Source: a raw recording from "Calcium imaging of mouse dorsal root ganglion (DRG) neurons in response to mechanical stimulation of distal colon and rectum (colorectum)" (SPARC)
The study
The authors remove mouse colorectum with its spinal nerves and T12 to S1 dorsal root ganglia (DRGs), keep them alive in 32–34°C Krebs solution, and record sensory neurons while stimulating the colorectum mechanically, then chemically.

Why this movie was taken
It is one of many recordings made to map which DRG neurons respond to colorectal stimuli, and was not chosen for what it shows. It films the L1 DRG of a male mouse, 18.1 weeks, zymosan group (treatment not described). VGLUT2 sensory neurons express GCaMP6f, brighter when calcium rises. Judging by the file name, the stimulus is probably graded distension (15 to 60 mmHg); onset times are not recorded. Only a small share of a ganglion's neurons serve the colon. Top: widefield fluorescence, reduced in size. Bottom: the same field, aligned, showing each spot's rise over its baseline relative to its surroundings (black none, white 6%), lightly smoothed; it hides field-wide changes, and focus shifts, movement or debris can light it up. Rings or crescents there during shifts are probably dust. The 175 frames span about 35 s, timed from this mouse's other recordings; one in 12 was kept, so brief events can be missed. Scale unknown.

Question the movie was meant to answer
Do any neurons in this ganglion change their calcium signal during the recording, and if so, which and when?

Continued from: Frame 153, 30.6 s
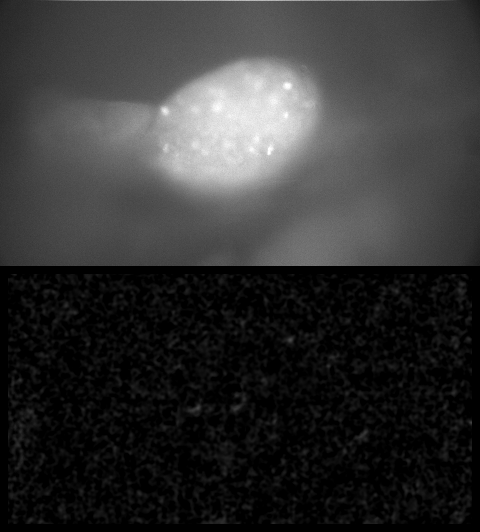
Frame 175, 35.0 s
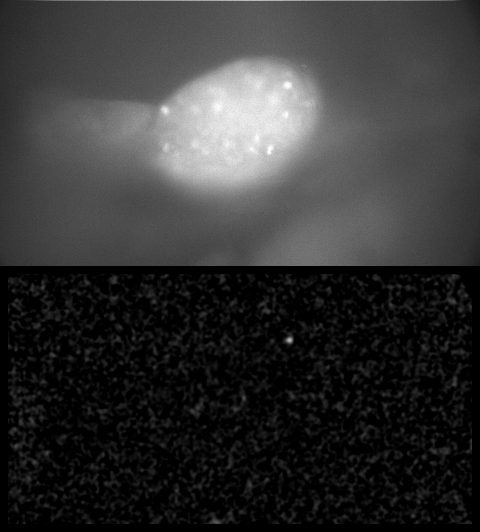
The far-end neuron raises its calcium again, after its earlier response had almost completely cleared. Its residue flickers near background from 31.4 to 32.8 s, is faint at 33.6 s, clear by 34.2 s and still raised at 35.0 s. A rise within about a second that then holds fits a new, smaller burst of spikes, with calcium entry again exceeding clearance.

The spot stays compact and in the same place in the tissue. The dust smear outside the ganglion fades between 34.2 and 35.0 s while the neuron's signal persists, so movement is an unlikely source, though its very bright neighbour leaves some doubt.

No other soma joins, and the ganglion does not move: it has kept one position since 30.2 s. If the displacements mark distension steps, the neuron now fires without one, more than three seconds after the last step ended, having been silent at the start of that strongest step. This makes spontaneous bursting more likely than a plain stretch response, although a delayed colonic contraction too weak to move the ganglion could still drive it.

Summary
The ganglion houses sensory somata whose axons reach the periphery and spinal cord. Spikes invading a soma open voltage-gated calcium channels, and GCaMP6f reports the calcium until pumps and mitochondria clear it.

Most somata showed no local rise. The nerve-end neuron was high from 0 s, sank from about 7 s and neared background by 15.7 s. An inner far-end neuron rose over 1.2–2.8 s and cleared over 6–10 s. An upper neuron jumped near 6 s, peaked near 9 s, fell until 12.5 s and rose again, more weakly, to 15.7 s. The nerve-end neighbour rose from about 7.5 s and faded over 12.7–18 s. A small lower-middle source rose from about 8 s, peaked near 14.5 s and faded until about 23 s.

An outer far-end neuron, a different cell on the other side of the very bright soma, rose from 19.7 s, peaked near 21.9 s, fell from about 23.5 s to a residue by 30 s and rose again by 34.2 s. The ganglion was displaced four times, by growing amounts: about 6.0–10.5, 12.5–17.1, 18.7–23.5 and 25.3–30.2 s.

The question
Mostly answered. Yes, a few neurons changed. The nerve-end neuron (high at 0.0 s, half-faded at 12.7 s), the outer far-end neuron (absent at 19.1 s, bright at 21.7 s, raised again at 35.0 s) and the small lower-middle source (bright at 12.7 s) are the best supported, because each stayed fixed in the tissue with its own time course in the raw image too. The inner far-end neuron (4.8 s), the upper neuron and the nerve-end neighbour (both at 10.5 s) are probable. A weak second lower-middle point (25.1 s) is tentative here, but a soma at that place clearly fires in the shear recording. The broad patch, gone by about 14.9 s, is uncertain. Crescents and outlines during shifts are not responses. No neuron rose at all four displacements or most at the largest, so none shows a graded distension response; brief or field-wide responses could be missed.

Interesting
1. The ganglion's displacements probably time the stimulus. Four growing shifts of 4.5–5 s match the four 5-second steps (15–60 mmHg) of a related preparation [PMC6513768]. Another distension recording of this ganglion shifts at the same times, and the shear recording shows no such steps. I am fairly confident, though pressure was not recorded. Test by logging pressure with the camera clock.

2. The outer far-end neuron rose about 1 s after the third shift began and fell as it ended, but not in the larger fourth, and it fired again with no shift. It is also strongly active during the shear recording. Spontaneous bursting, or a stretch afferent that adapted, could explain this. I am confident of the calcium rise, less of its cause. Test with unstimulated recordings, then nerve block, which should abolish colonic drive but spare soma-generated firing.

3. The nerve-end neighbour and the small lower-middle source dipped between the first two shifts and recovered at the second, then stayed low in the stronger ones. Stretch drive followed by adaptation is possible, and so is chance. Confidence is low. Test with repeated pressure-timed distensions in varied order.

